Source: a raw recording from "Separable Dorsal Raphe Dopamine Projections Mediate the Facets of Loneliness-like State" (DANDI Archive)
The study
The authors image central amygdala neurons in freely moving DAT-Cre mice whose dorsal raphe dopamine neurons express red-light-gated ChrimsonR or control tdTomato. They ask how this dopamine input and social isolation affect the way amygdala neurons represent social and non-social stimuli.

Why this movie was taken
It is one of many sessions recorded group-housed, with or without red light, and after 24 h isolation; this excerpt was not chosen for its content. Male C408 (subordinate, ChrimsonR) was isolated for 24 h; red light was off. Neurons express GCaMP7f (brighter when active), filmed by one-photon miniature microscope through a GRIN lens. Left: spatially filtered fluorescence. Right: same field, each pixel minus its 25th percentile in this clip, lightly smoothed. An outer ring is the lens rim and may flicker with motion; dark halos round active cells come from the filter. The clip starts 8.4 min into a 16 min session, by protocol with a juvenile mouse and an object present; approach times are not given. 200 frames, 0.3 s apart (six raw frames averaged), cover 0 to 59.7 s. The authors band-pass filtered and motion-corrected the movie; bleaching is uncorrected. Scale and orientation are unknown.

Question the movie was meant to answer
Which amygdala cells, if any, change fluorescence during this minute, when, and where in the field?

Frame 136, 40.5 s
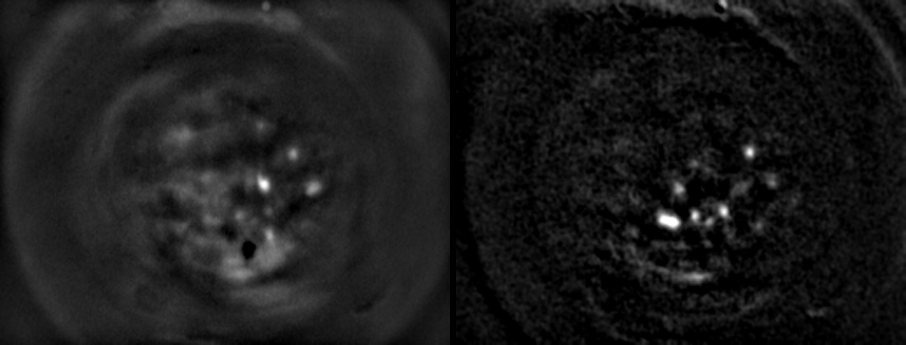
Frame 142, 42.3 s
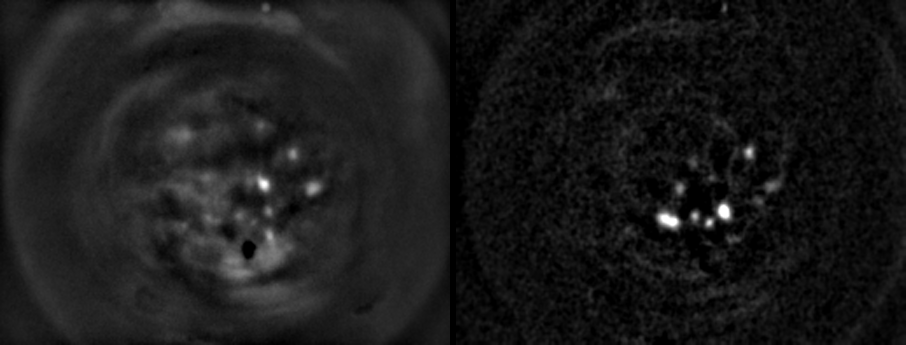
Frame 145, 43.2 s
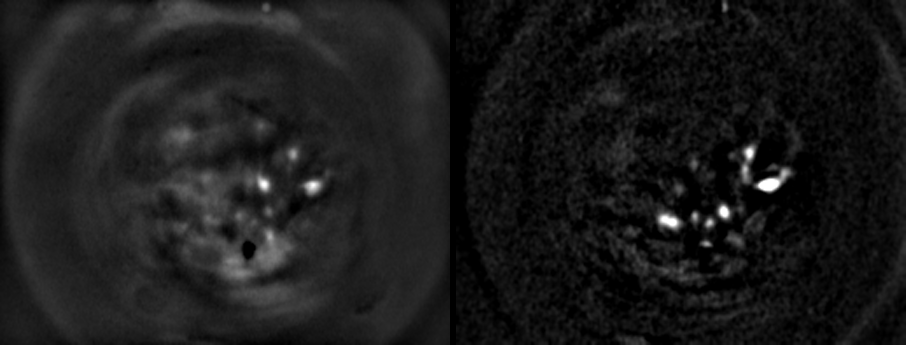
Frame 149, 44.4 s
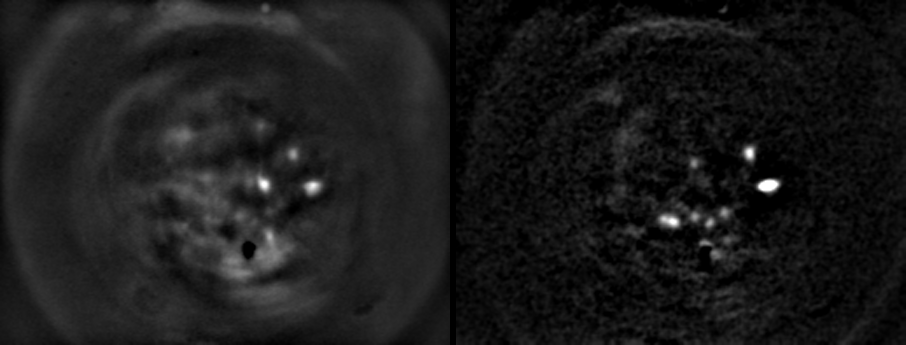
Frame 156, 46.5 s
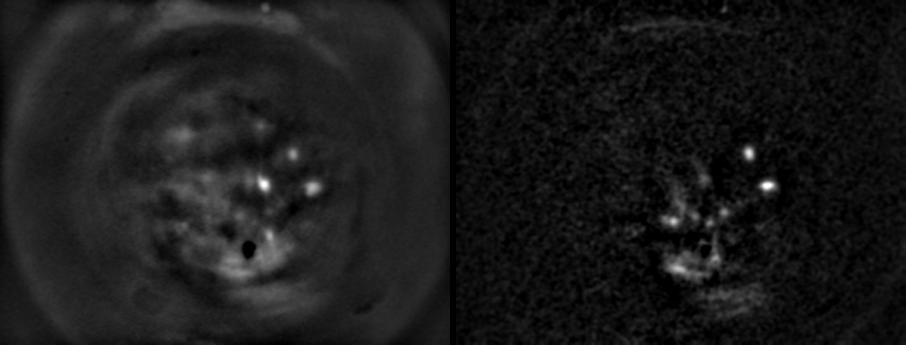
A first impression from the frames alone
A sustained displacement or focus change overlaps the long ensemble. A thin bright crescent sits at the near border of the dark spot from about 42.6 to 51.0 s, and the rim is repeatedly raised from 40.5 to 51.0 s. Both are gone by 52.8 s. A bright sliver fixed to the border of a non-fluorescent spot is what a small lasting shift would leave after baseline subtraction. The notes treat motion as brief flickers. Consequences (inference): weak signals touching the spot, such as the 44.7 s source, are less secure as neurons, and the ensemble may accompany a movement bout or posture change. The brightest cells show strong asynchronous changes without paired bright and dark edges, so displacement cannot explain them.

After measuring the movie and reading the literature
Same amygdala cells fire when brain image shifts
In three one-minute clips from one mouse, the picture of the amygdala slid very slightly in the same direction against the lens once per clip, and each time four of 22 marked sites lit up together, which may mean that a small cell group accompanies some movement or posture, although behaviour was not seen.

What could not be tested comes first: no behaviour video, uncorrected frames, axial position or whole sessions were available, so the cause below is inference.

The first reader saw a bright sliver on a dark spot and a raised lens rim, and inferred a tissue shift during a long ensemble. The pixels confirm a shift. The sliver has a dark partner on the opposite border, hidden in the right panel because that is black below -0.6. Rim and specks move together by about 1 px while inactive tissue does not follow. As the authors locked the movie to tissue, I infer that the rim shows lens or microscope moving relative to brain. It begins near 38 s with the ensemble, earlier than the reader wrote, first sideways, then down, and is mostly over by 53 s. Defocus was not found, with a weak test.

Displacement does not make the bright cells: 9 of 14 ROIs reach at least three times the largest predicted motion signal, and cells rise, fall and sometimes fire separately. Weak sources at the spot remain insecure.

The added result is recurrence, in one mouse. 3 of 3 clips of C408 contain one sustained rim shift of the same direction. Of 22 ROIs found from variance alone, 6, 5 and 5 rise with it, and 4 rise in all three clips, against 0.31 expected by chance labels. Two of the four may be one cell. Their time course follows displacement in held-out sessions at r 0.83-0.87.

Several measurements go against a stronger claim. Most ROIs do not join, and the brightest cell of this clip does not recur. General activity maps correlate across sessions as well as event maps. A coarser test on the most variable pixels fails in the third clip and in all three other mice. Core cells rise slightly in other displacements. There are three episodes, with axis chosen after inspection; one session pair reaches only P 0.034. The one-minute excerpts hold one episode each and could exaggerate a one-to-one link; frame averaging and baseline subtraction could not choose the same cells.

My reading is that one movement or posture both displaces the brain and accompanies a small amygdala group, at about even odds. An axial shift or chance remains possible; registration pulled by active cells is unlikely.

The source paper, the nearest one opened, corrects lateral motion and co-registers cells but in the passages read does not relate the two. Motion artefacts and behaviour-linked ensembles are known kinds; what is left as new is this coincidence in one mouse.

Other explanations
(a) Displacement creates the signals at edges. FOR: it makes the spot crescent and rim bands, explains weak ROIs, and core signal rises slightly in dy-only excursions. AGAINST: size and asynchrony of 9 of 14 ROIs, solitary firing, outside-event slopes predict 0.3-1.2 against 4.2-6.2 (extrapolated). Likelihood for bright cells 0.02; weak sources touching the spot, including the 44.7 s one, are unresolved.
(b) An axial shift tied to the lateral one brings the same cells into view. FOR: explains recurrence of place and direction; axial position unmeasured; blur test insensitive. AGAINST: contrast of inactive tissue and spot nearly unchanged; cells fluctuate while dx is steady and no consistent fast coupling, though single correlations reached 0.8. Likelihood as main cause 0.1.
(c) Active cells bias the rigid registration. FOR: would recur in direction. AGAINST: inactive tissue does not move with the rim; simulated dx bias is 0 to -0.105 px at observed brightness, against +0.71 to +1.17 observed. Likelihood 0.03.
(d) Non-rigid correction or the display processing separates rim from tissue. FOR: Methods describe NoRMCorre patches after the rigid step and the state of the file is not specified. AGAINST: would not by itself choose the same cells. Likelihood as main cause 0.05; size may be altered.
(e) Coincidence of slow signals. FOR: only three episodes, one pair at P 0.034. AGAINST: checks. Likelihood 0.15.
(f) Red light drives the ensemble. AGAINST: present in 2 light-off clips. Likelihood 0.01.

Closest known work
Nearest opened: PMC12316461 (opened, passages), the same data. Same: lateral motion is acknowledged and cells are co-registered across sessions. Differs: it corrects motion and reports little overlap of socially excited cells; it does not ask whether displacement coincides with a recurring cell set. That coincidence, in one mouse, is what is left as new.
PMC9265215 (opened, passages): shaking in one-photon head-mounted imaging, and population activity altering features used for registration. Same artefact class; no recurring ensemble.
PMC13674593 (opened, passages): CeA Isl1 neurons control biting and jaw force. Makes a head-muscle action plausible; no lens displacement found in what I read.
PMC9518861, PMC12214772 (abstract openings only): motion-induced fluorescence artefacts.
PMC11617152 (abstract opening only): CeA projection to a jaw nucleus.
PMC8376248 (abstract opening only): ensembles stable for weeks in visual cortex.

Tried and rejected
Focus change: contrast changed at most 4%, but an added 0.7 px blur changes it only about 2%, so small axial shifts remain possible. Activity-biased registration: rejected by simulation. Jitter coupling with cell brightness: inconsistent. Displacement size against active-ROI count: rho 0.46, 0.40, 0.22 in C408 clips; -0.13 and 0.23 in two other mice; undefined in the fifth movie, one ROI. Best-axis test on top-variance pixels: P <0.006 in two C408 clips, 0.315 in the third, not significant in three other mice. My first report's hand-chosen cells (five of six) and whole-map correlations were replaced by the blind ROI count, because general activity maps correlate equally well.
Processing: 0.3 s averaging hides faster jitter and smooths onsets but cannot choose the same cells in three sessions. The right panel's percentile subtraction hides dark edges; the shift itself is measured in the left panel. One-minute excerpts could produce the appearance of a one-to-one link, since each holds one episode; whole sessions were not available. Circular shifts wrap clip ends, and the 16122119 episode begins before its clip, so its onset is unseen.

